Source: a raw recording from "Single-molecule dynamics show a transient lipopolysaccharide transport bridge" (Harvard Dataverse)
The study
The authors label one subunit (LptA, B, C, D or E) of the machine that carries LPS from inner to outer membrane in bacteria (inferred live Escherichia coli) and film single molecules by TIRF, which lights only the cell side next to the coverslip.

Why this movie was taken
One of several recordings for tracking LptB, the cytoplasmic ATPase of the inner-membrane complex, in cells with arabinose-inducible LptC(G153R), a mutant with disrupted LptA binding. Here it is induced (dose unknown); uninduced movies are controls. Yellow to white: labelled LptB (tag unknown; file name says "jf-dye"). Blue: cell bodies from one inverted phase-contrast still taken about 37 s earlier, repeated in every frame, so it cannot show change and may be offset. 150 frames, 0.10 s apart, 0 to 15.2 s, the start of a 51 s recording; no stimulus during it. Spot-rich 30.7 µm square crop, 0.080 µm per pixel, smoothed, background subtracted, fixed contrast, no bleach or drift correction. Brightness and spot counts are not comparable between movies. Spots may vanish by bleaching, blinking or leaving the lit zone; some may be dye on glass.

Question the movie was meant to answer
How do individual LptB molecules behave over time, moving or staying in place, when LptC(G153R) is induced, compared with uninduced cells?

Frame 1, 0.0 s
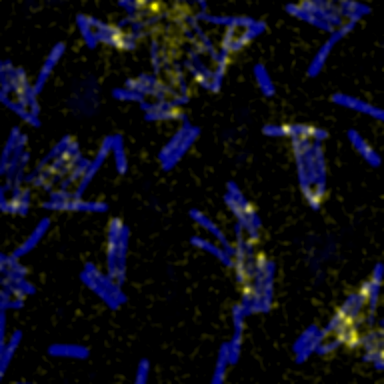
E. coli builds lipopolysaccharide (LPS) at its inner membrane but needs it on the outer face of its outer membrane, where it blocks many antibiotics and detergents. From other work, two LptB subunits hydrolyse ATP on the cytoplasmic side of LptF and LptG, which extract LPS from the inner membrane and push it through LptC, along a periplasmic bridge of LptA, to LptD and LptE. A complete bridge should tether LptB to the slow-moving outer membrane, whereas an unbridged LptB2FGC complex should drift within the inner membrane. Induced LptC(G153R), which binds LptA poorly, could compete with any normal LptC and release LptB from that tether; the movie tests this through LptB's motion.

At the start, labelled LptB appears as a few compact spots at cell edges and ends, over dimmer, patchier signal, mostly in clustered rods; several isolated rods show little or none. The compact spots could be slow complexes or several molecules together, and the haze could include faster ones blurred during exposure. Spots off the outlines may be dye on glass or reflect the earlier cell image's offset. One frame cannot show whether LptB is bridged or free.

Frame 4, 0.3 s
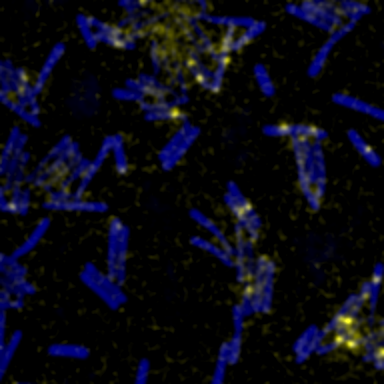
LptB already shows two kinds of behaviour within three exposures. Some spots hold their place: one at a rod end beneath the large upper cluster and another at the edge of the group just below it stay within roughly 0.1 µm, as expected if those complexes are bridged to the outer membrane. In other work, untethered inner-membrane complexes typically wander a few tenths of a micrometre in this time, so 0.3 s only hints at tethering, and dye stuck to glass would also stay still.

Other LptB signal is short-lived. The spot at the tip of the V-shaped group fades steadily, while one beside the central cluster lasts to 0.2 s and then largely disappears. In the central cluster's upper rods, a compact spot becomes a broader, divided patch, perhaps through movement or because several molecules overlap. These changes could reflect mobile LptB, but bleaching, blinking or exit from the lit zone fit too, so release by LptC(G153R) is not shown.

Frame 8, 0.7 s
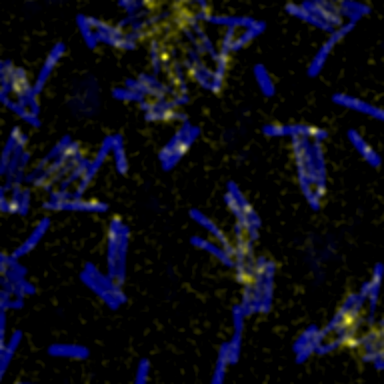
LptB molecules now divide more clearly by motion. In the upper cluster one gives the plainest drift so far, moving about 0.7 µm in small steps along one direction between 0.4 and 0.7 s and passing the rod-end spot that had held still, which is itself lost by 0.6 s. Such a path fits a complex drifting in the inner membrane. The spot at the edge of the group below, earlier listed as stationary, creeps about 0.2 µm along its rod by 0.6 s, then sits roughly 0.3 µm further on and dimmer at 0.7 s, which weakens its case for tethering. A spot in the rod capping the V-shaped group also shifts about 0.4 µm along the cell before dimming at 0.7 s.

LptB in the lone rod nearby stays in place throughout, and the main spot in the lower-right cluster persists, as bridged complexes would. A new spot in the upper cluster sharpens from 0.5 s and barely moves; another appears in the paired rods only at 0.7 s. These may be molecules slowing, entering the lit zone or leaving a dark state. Without the uninduced comparison, none of this can be assigned to LptC(G153R).

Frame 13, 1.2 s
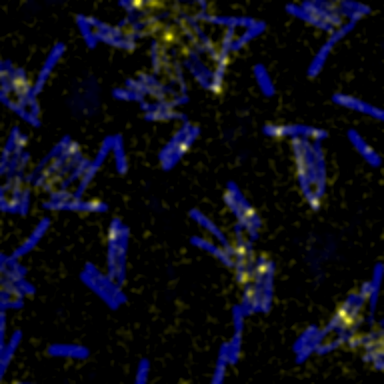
LptB mostly holds its sites now, and the largest apparent move is two molecules. Beside the V tip, one LptB dims as another brightens about 1 µm away at the tip itself. Both are visible at 0.6 and again at 0.8 s, so no molecule crossed; the tip molecule then stays within roughly 0.1 µm to 1.2 s.

In the capping rod, the LptB that had been creeping is back at 0.8 s where it was last seen, and holds there within about 0.2 µm to 1.2 s. Its dimming was therefore probably a blink, and the complex moved and then paused. Capture by an LptA bridge could do that, as could chance slow diffusion.

LptB in the paired rods holds within about 0.15 µm for all six exposures despite flickering, which strengthens its case for tethering. The drifting molecule below the upper cluster is lost by 1.0 s.

In the upper cluster, the apparent jump is also two molecules: both are visible at 0.9 and 1.0 s before the older one fades. Similarly, the central cluster gains new spots while an earlier one persists, so LptB there has not visibly scattered from one site.

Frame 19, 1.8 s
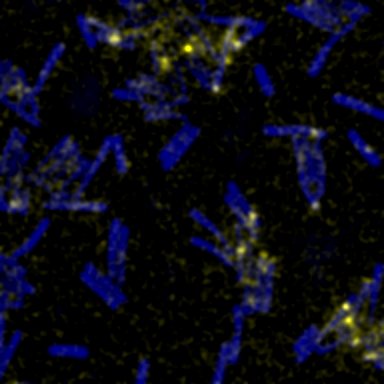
Several LptB molecules now reveal more by how long they hold a site than by how far they travel. In the lone rod LptB persists, and in the central cluster one site stays occupied to 1.8 s. Bridging to the outer membrane would explain such dwells, but stuck dye could too. At the tip of the V-shaped group, the same LptB molecule is still present but creeps roughly 0.3 µm toward the end of the cell by 1.6 s, so it is slow rather than fixed.

In the paired rods, LptB dims and shifts perhaps 0.3 µm by 1.4 s, then is lost by 1.5 s. That weakens the earlier case for tethering, although noise in a fading spot could create the shift. In the lower-right cluster, one spot creeps roughly 0.6 µm while its neighbour holds still, suggesting different mobility within the same group.

The upper cluster's bright molecule stays put until 1.4 s and is still dimly present at 1.5 s, when another is already lit over 2 µm away. The two are therefore separate molecules, and no jump is needed.

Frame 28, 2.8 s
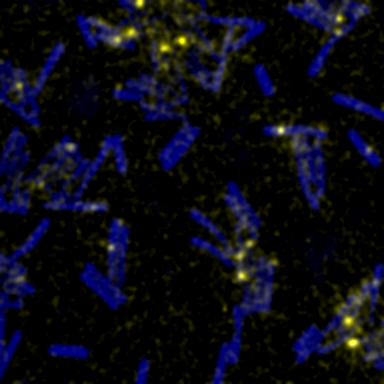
A single LptB molecule gives the clearest sign yet of drift in the inner membrane. In the middle of the upper cluster, it creeps about 0.7 µm in small steps between 1.8 and 2.8 s, staying traceable as it dims and recovers. That wandering is more than expected of a complex bridged to the outer membrane, although overlapping, blinking neighbours could mimic it. At the cluster's left side, a molecule appearing at 2.1 s shifts about 0.5 µm by 2.4 s and then lingers, while LptB beside it barely moves. Bridged and unbridged complexes in nearby cells could explain this contrast.

LptB also holds its site in the lone rod and the lower cluster, and a new one in the rod capping the V-shaped group flickers in place from 2.4 s. The long dwell at the V tip ends by 2.2 s, through bleaching or departure. A brief spot near 2.2 s lies away from any cell, probably stray dye, so brief signals alone do not identify LptB.

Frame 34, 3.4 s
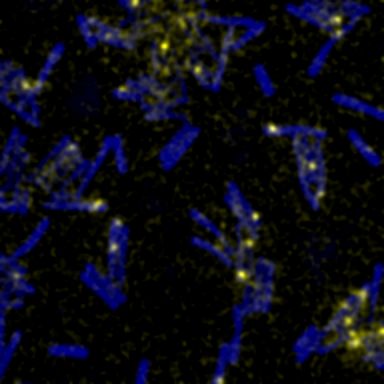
LptB in the rod capping the V-shaped group now looks mobile: it creeps about 0.7 µm toward the cell pole between 2.8 and 3.4 s in small steps along one path, so the earlier "flickers in place" no longer holds. A complex diffusing in the inner membrane without a complete bridge could do this. In the right part of the upper cluster, a molecule clearly lit from 3.1 s also shifts about 0.7 µm by 3.4 s.

Other LptB is confined. The upper of two bright spots in the lower-right cluster stays within about 0.1 µm for all seven exposures, as does one in the central cluster despite dimming at 3.1 s. Bridging to the outer membrane would explain that, though stuck dye would too. LptB in the lone rod only dims at 3.4 s and does not leave its site. The drifter in the middle of the upper cluster barely moves before fading by 3.4 s, so it may have slowed before bleaching or leaving. Mobile and confined LptB therefore coexist, but this alone cannot show that LptC(G153R) causes the drift.

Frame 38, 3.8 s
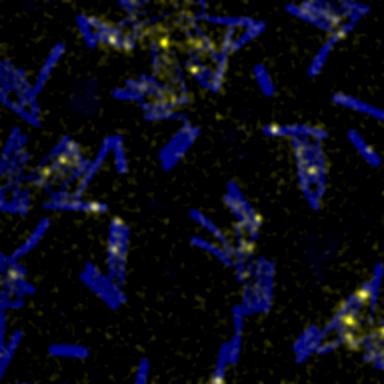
Several LptB molecules now stay near one site, including one that was drifting. In the rod capping the V-shaped group, LptB stops its creep and stays near the cell pole within roughly 0.2 µm. It could have been captured by an LptA bridge, but the curved pole could also simply confine a freely diffusing complex. Inside the V, another molecule holds until 3.6 s, then shifts about 0.3 µm as it dims, so a slow complex need not stay slow.

LptB in the lone rod brightens again at its usual site at 3.5 s, having dimmed in place without moving. In the lower-right cluster two sites stay put while brightening, perhaps because another molecule joins or the complex sits better in the lit zone. The central cluster's lower molecule stays within about 0.2 µm to 3.7 s, then nearly vanishes; bleaching or departure would both fit. In the left group, haze sharpens into two spots from 3.6 s, perhaps as LptB slows there.

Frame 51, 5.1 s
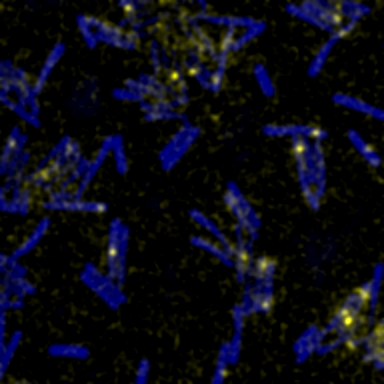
The longest-held LptB sites persist while other molecules are lost, move or appear. LptB in the lone rod still occupies the site seen at 0 s, and one spot in the lower-right cluster stays within about 0.1 µm throughout this interval. Free diffusion would rarely give such dwells; bridging to the outer membrane would, as would stuck dye. A second LptB molecule lights up in the lone rod at 4.0 to 4.2 s, roughly 0.7 µm nearer the pole, and is lost again while the first stays.

In the capping rod, LptB at the pole is lost by about 4.2 s, so its arrest was brief. Signal roughly 3 µm away at the opposite end is already visible beside it at 4.0 and 4.1 s, so that is another molecule.

In the upper cluster, two bright molecules hold until 4.7 s, then one disappears and the other dims and shifts about 0.5 µm by 4.9 s. The spot that brightens below them was already faintly present, so no long jump is needed; it then drifts about 0.4 µm by 5.1 s, as an unbridged complex could.

The left group's two spots revert to haze, through movement or bleaching. LptC(G153R)'s contribution remains untested.

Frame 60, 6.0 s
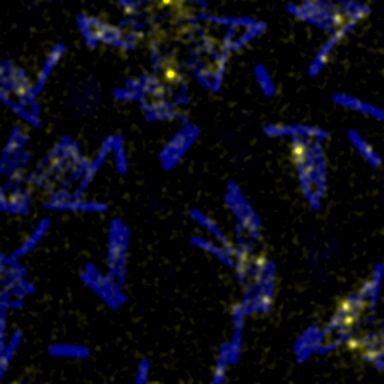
Confinement now dominates LptB's behaviour, with one fairly clear wanderer. In the lower-right cluster one LptB molecule still holds within about 0.1 µm, and two neighbours dim and return near their own sites. Inside the V, LptB flickers but stays within roughly 0.2 µm. In the upright pair of rods below the left group, a different pair from the one described earlier, it stays within roughly 0.4 µm until 5.9 s and is lost at 6.0 s, so that molecule probably bleached or blinked near its site. Bridging to the outer membrane would explain such dwells, though stuck dye would too.

In the rod hanging below the upper-right cluster, LptB appears by 5.3 s and wanders about 0.5 µm back and forth, as an unbridged inner-membrane complex might.

In the upper cluster, two molecules about 1.5 µm apart are both visible at first, then brighten alternately, which mimics hopping. The left one, earlier described as drifting, is back within roughly 0.3 µm at 5.9 s, weakening the case for sustained drift unless a second molecule took its place.

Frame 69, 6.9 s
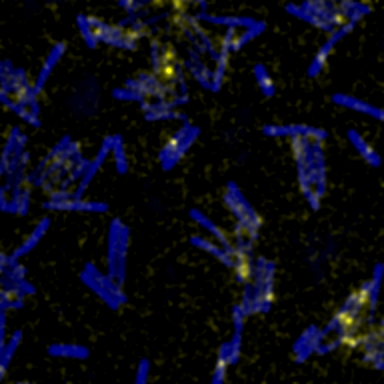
Labelled LptB again splits within a single group of cells. In the lower-right cluster, the longest-held molecule stays within about 0.1 µm, as expected of a bridged complex (or stuck dye). Its upper neighbour, earlier described as returning to its own site, creeps about 0.8 µm toward it by 6.9 s, with both visible throughout. A spot in the thin rod hanging below the central cluster moves a similar distance along the cell. Both paths fit complexes drifting without a complete bridge, though overlapping blinkers could mimic the first.

In the central cluster, an elongated patch sharpens from 6.3 to 6.6 s, then spreads downward, possibly a brief pause in a moving complex. LptB inside the V holds its site until it fades by 6.6 s, so it more likely bleached or blinked than moved away.

LptB appears by 6.5 s in a short, previously dark rod, and by 6.9 s in the paired rods just below the upper cluster. These last are different cells, almost 10 µm from the upright pair whose molecule was lost at 6.0 s, so the new spot says nothing about whether that one blinked or bleached.

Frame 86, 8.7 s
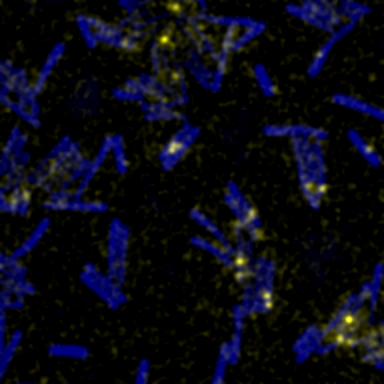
LptB in the upper cluster again mixes one real drift with neighbours that alternate. At first three LptB sites lie in a line: a molecule near the middle, already visible at 6.9 s, another lighting about 0.7 µm above it from 7.1 s, and a third below, seen until 7.4 s. The middle and upper ones are both visible at 7.1, 7.2, 7.4 and 7.5 s, so the apparent early shift is two molecules alternating. The upper one then drifts about 0.8 µm in small steps between 7.6 and 8.1 s and holds its new site to 8.7 s, as a complex without a complete bridge could do before slowing or being captured.

Elsewhere, LptB alternates between moving and lingering. In the short rod it shifts about 0.4 µm toward the pole by 7.2 s and stays nearby, where the cell end alone could confine it. In the thin rod below the central cluster, the earlier creeper stops, then fades in place. Such pauses could be brief capture by LptA or chance slow diffusion.

The longest-held molecule in the lower-right cluster still stays within about 0.1 µm, fitting bridging or stuck dye. In the paired rods, neighbouring LptB signals flicker, which can imitate movement.

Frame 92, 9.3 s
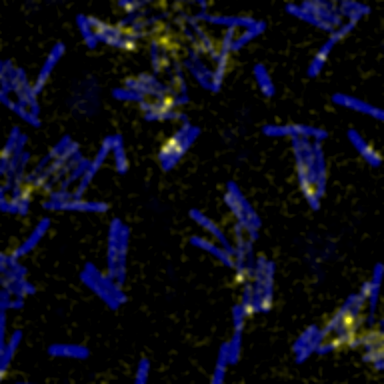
LptB is now mostly confined, and its apparent hops are better explained by molecules alternating between nearby sites. In the central cluster, two LptB sites about 1 µm apart are both occupied until 9.0 s; the upper fades, while the lower dims by 9.1 s and brightens in place by 9.3 s, so no molecule need have crossed. LptB appearing at the cluster's base by 9.1 s stays within about 0.1 µm. So does one in the group below the upper cluster from 9.0 s as it brightens, perhaps a complex coming into the lit zone or a dye leaving its dark state.

In the paired rods, what had looked like one patch is now two and by 9.2 s three LptB spots, each 0.5 to 1 µm from the others. In the upper cluster, the molecule that had drifted holds its new site until 8.9 s and nearly vanishes at 9.0 s; signal returns there by 9.3 s, from a blink or another molecule. The longest-held LptB in the lower-right cluster dims around 9.0 s and recovers without moving. Bridging or stuck dye would explain this, but dwells of a few exposures are too short to prove tethering.

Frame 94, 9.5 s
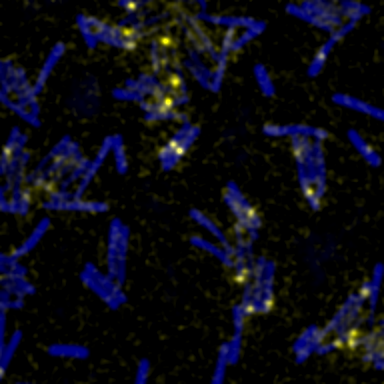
LptB's longest-held bright molecule goes dark. In the lower-right cluster, the molecule that has kept its place since the first exposure disappears at 9.4 s between one exposure and the next, after 9.3 s within about 0.1 µm. Loss in a single step without prior movement fits bleaching or blinking of one dye better than slow release, although a sudden departure cannot be excluded. Signal about 1.3 µm below it resolves into two spots by 9.5 s, but that lower site already held weak signal at 9.3 s, so no jump is needed.

Crowding also blurs identity. In the paired rods all three LptB spots are lit at 9.4 s; at 9.5 s the one near the pole dims while the others stay within about 0.2 to 0.4 µm. At the left of the upper cluster, two neighbouring molecules trade brightness in place.

LptB newly visible at 9.4 s in the central cluster's upper rods brightens without moving, while another in the group below the upper cluster brightens and shifts perhaps 0.3 µm. Over 0.2 s, neither can be classed as bridged or free.

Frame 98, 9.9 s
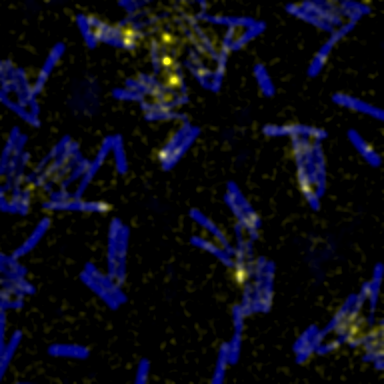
LptB mostly brightens or fades at fixed sites, so dye switching or changing position in the lit zone explains more than travel. In the upper cluster, one LptB site brightens steadily from a faint start without moving, while another about 3 µm away fades in place by 9.8 s. Both are visible at 9.6 and 9.7 s, so neither replaces the other by a jump.

In the paired rods, the LptB signal near the pole, dim at 9.5 s, is bright again at 9.6 s and is the clearest one left at 9.9 s; it had probably flickered rather than left. LptB at the pole of the rod below the left group stays within about 0.3 µm from 9.6 s, where tethering and simple confinement by the pole are both possible.

Near the V tip, LptB creeps about 0.4 µm along the cell edge and spreads, weakly suggesting a drifting, unbridged complex. In the lone rod, LptB holds its old site, as a bridged complex or stuck dye would.

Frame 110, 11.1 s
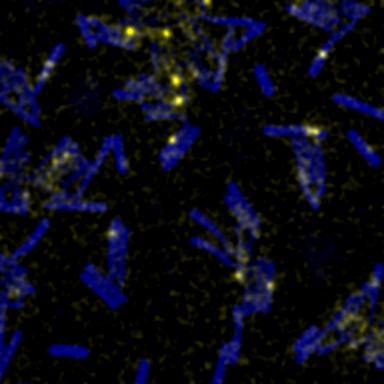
LptB mostly keeps or changes occupancy at local sites, so lost signals next to new ones again look like travel. In the upper cluster, a column of LptB molecules gains a new lowest member by 10.7 s, while one above it holds until 10.9 s and is gone at 11.1 s. Because all were visible together, bleaching, blinking or departure explains this without a jump. The molecule between them stays within roughly 0.3 µm, as slow or bridged LptB could.

In the paired rods, LptB near the pole dims by 10.1 s, and signal then settles about 1.4 µm away from 10.7 s. A drifting, unbridged complex could do this, but several neighbouring sites flickered there earlier, so identity is uncertain.

In the left group, haze again sharpens into two LptB spots by 10.5 s; the upper stays put, possibly because LptB slowed. One central-cluster site also persists. LptB at the V tip and at the pole below the left group is lost by 10.5 s, so those dwells were brief.

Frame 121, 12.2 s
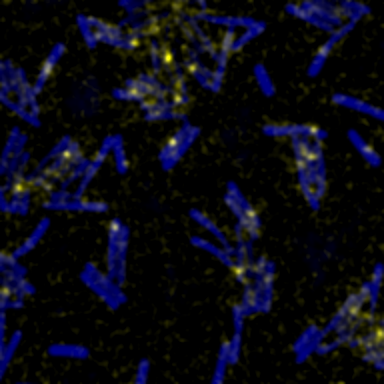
Several LptB molecules hold their sites for the full second while their neighbours go dark, so slow complexes and dye switching again outweigh visible travel. In the left group, the upper LptB site stays within about 0.3 µm, as does LptB in the paired rods just below the upper cluster and the lowest molecule of that cluster's column. Dwells of this length favour bridging to the outer membrane more than the brief ones did, though stuck dye remains possible.

The column's top molecule is lost by 11.4 s. The one beneath it brightens at 11.3 s, then dims while slipping roughly 0.5 µm by 11.7 s, as an unbridged complex might. The spot about 2 µm away at 12.0 s is probably another molecule. In the central cluster, two sites roughly 1.4 µm apart are both occupied at 11.3 s, so their later alternation needs no crossing.

The LptB that appears from 11.4 s at one end of the upright pair lies in a different cell from the rod-pole molecule lost at 10.5 s, so it is not that molecule returning. Signal about 0.9 µm away along the pair at 11.1 s could be the same complex drifting to the pole, where it then stays within about 0.3 µm.

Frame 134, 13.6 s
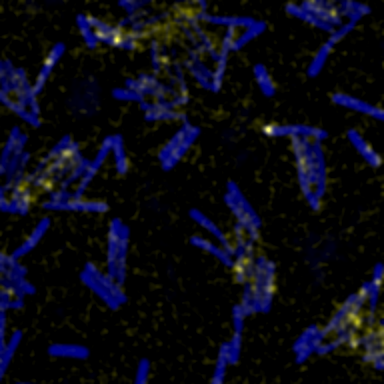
LptB's longer dwells now partly break up while a few persist. The left group's upper LptB site stays occupied within about 0.2 µm, as does one in the central cluster, despite dimming at 13.2 s; bridging to the outer membrane or stuck dye would explain both. In the paired rods below the upper cluster, LptB fades almost in place by 12.9 s, so it more likely bleached or blinked than drifted off. The lowest molecule of the upper cluster's column shifts roughly 0.5 µm by 12.6 s and then dims, and weaker signal lingers nearby to 13.4 s, weakening its earlier case for bridging.

At that cluster's lower edge, LptB is already visible at 12.4 s and brightens in place to 13.2 s, so it is not the column molecule relocating. In the capping rod, LptB fades at one end, then appears at the opposite pole by 13.6 s, almost 4 µm away. Membrane diffusion would be too slow for that, so these are probably separate molecules.

In the lone rod, the old site stays occupied as faint signal appears about 1 µm toward the pole. Both are visible together at 13.3 to 13.6 s, so this is a second molecule, not departure of the first.

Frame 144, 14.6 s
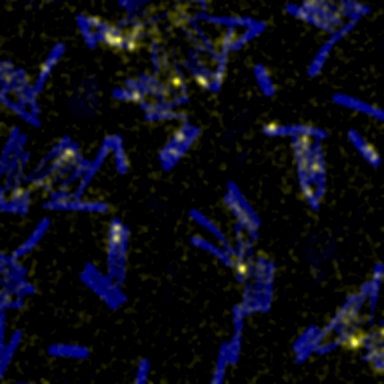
LptB's dwells at fixed sites remain the clearest behaviour, and the left group's upper site now gives one of the longer ones. It has been occupied since about 10.5 s and stays within roughly 0.2 µm here, brightening and dimming in place. Bridging to the outer membrane could hold it, as could stuck dye. In the central cluster, a blurred patch sharpens by 14.1 s into one LptB spot that stays within about 0.2 µm, perhaps a complex slowing or a neighbour going dark.

LptB at the capping rod's pole holds until 14.4 s, then shifts roughly 0.3 µm inward, so the curved pole may have confined an unbridged complex.

In the lower-right cluster, the bright spot at 14.6 s is not the upper molecule from 14.3 s jumping 2.5 µm, because its site already held weaker signal. In the lone rod, LptB keeps its long-held site while the second molecule nearer the pole brightens at 13.9 s, dims by 14.3 s and is back at 14.5 s, wandering within about 0.4 µm. One cell can therefore hold a nearly fixed LptB and a looser one side by side.

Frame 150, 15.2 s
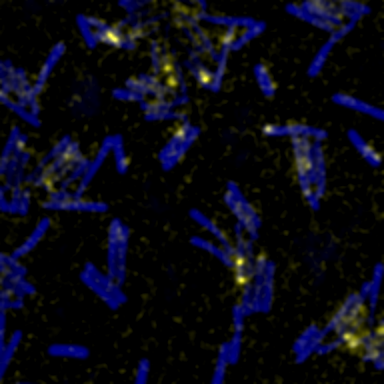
LptB keeps the same mix to the end: most molecules hold their sites or go dark there, and a few wander. In the upper cluster's column, LptB dims at one site at 14.8 s as another spot appears about 1.6 µm away. Faint signal remains at the first site and brightens in place by 15.1 s, so two molecules are present and no jump is needed. The newcomer creeps about 0.5 µm toward its neighbour, as an unbridged complex could.

In the central cluster, LptB shifts roughly 0.5 µm, and at 15.2 s a second site about 1.4 µm away, weakly lit at 14.9 s, shines alongside it, again favouring separate molecules.

LptB in the paired rods below the upper cluster stays within about 0.3 µm, fitting a slow or bridged complex. In the upright pair below the left group it fades in place by 15.1 s. The lone rod's LptB is still at the site it held at 0 s, with the second molecule beside it. The left group's long-held site dims and shifts about 0.3 µm from 15.1 s, so that dwell may be ending. Whether LptC(G153R) loosens LptB needs the uninduced cells.

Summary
LptB powers LPS extraction from the inner membrane as part of LptB2FGC. From other work, LptA then bridges that complex to LptD/E in the outer membrane. A bridged LptB should hardly move, whereas an unbridged one should drift.

Both behaviours appear throughout the 15.2 s. In the lone rod, LptB occupies one site from 0 to 15.2 s, wandering by only about 0.04 µm (standard deviation), while a second molecule nearer the pole comes and goes beside it. A lower-right molecule holds within about 0.1 µm from 0 to 9.3 s, then goes dark in a single exposure, as one bleaching or blinking dye would. Other LptB drifts: about 0.9 µm in the upper cluster (0.2 to 0.8 s) and 0.7 µm there (1.8 to 2.8 s), 0.7 µm toward a pole in the capping rod (2.8 to 3.4 s), 0.8 µm in the lower-right cluster (6.0 to 6.9 s) and 0.8 µm in the upper cluster (7.6 to 8.1 s). Many apparent long jumps were separate molecules visible together, with one going dark. Dwells often ended by fading in place, probably through bleaching or blinking. No steady shift toward either behaviour was evident.

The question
The movie answers this partly. With LptC(G153R) induced, LptB is mixed: some molecules stay in place, others drift, and a few seem to switch. Staying is best shown by the lone rod (0 to 15.2 s) and the lower-right cluster (0 to 9.3 s). Dye on the glass explains little, since bare glass covers over half the field yet shows only one bright spot, though dye stuck to a cell remains possible. Staying is not proof of a bridge: in other work TonB, an inner-membrane protein, was confined to a radius of about 0.27 µm (PMC5147803). Poles and overlapping blinkers confuse some cases too.

Tracked the same way, LptB moves a median of 0.21 to 0.24 µm in 0.5 s in this and three other induced movies, and 0.23 and 0.30 µm in two uninduced ones. These crops therefore give no sign that induction frees LptB. They do not exclude it, because the tracks are short and crowded, favour bright slow molecules, and vary between movies; the induced level of mutant is also unknown.

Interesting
First, single LptB molecules seem to move and then pause (capping rod, 2.8 to about 4.1 s; upper cluster, 7.6 to 8.9 s). This could be reversible capture by LptA bridges. Confidence is low to moderate, since chance slow diffusion or a pole could do it. Sparse labelling, track segmentation and simultaneous LptD imaging would test it.

Second, the central cluster lights up repeatedly near the same place (2.8, 6.9, 9.9 and 15.2 s). Long-lived transport sites could recruit successive complexes, or one fixed molecule or overlapping cells could explain it. Recurrence is moderately sure, its cause is not. Mapping many localizations in isolated cells, with a dye-only control, would help.

Third, LptB signal differs strongly between cells: several isolated rods stay nearly dark while clustered rods show haze and spots. Expression, labelling, contact with the glass or cell overlap could differ. The pattern is fairly sure, a biological cause unlikely to be settled here. Whole-cell imaging with an expression reporter and uniform membrane dye would separate these.

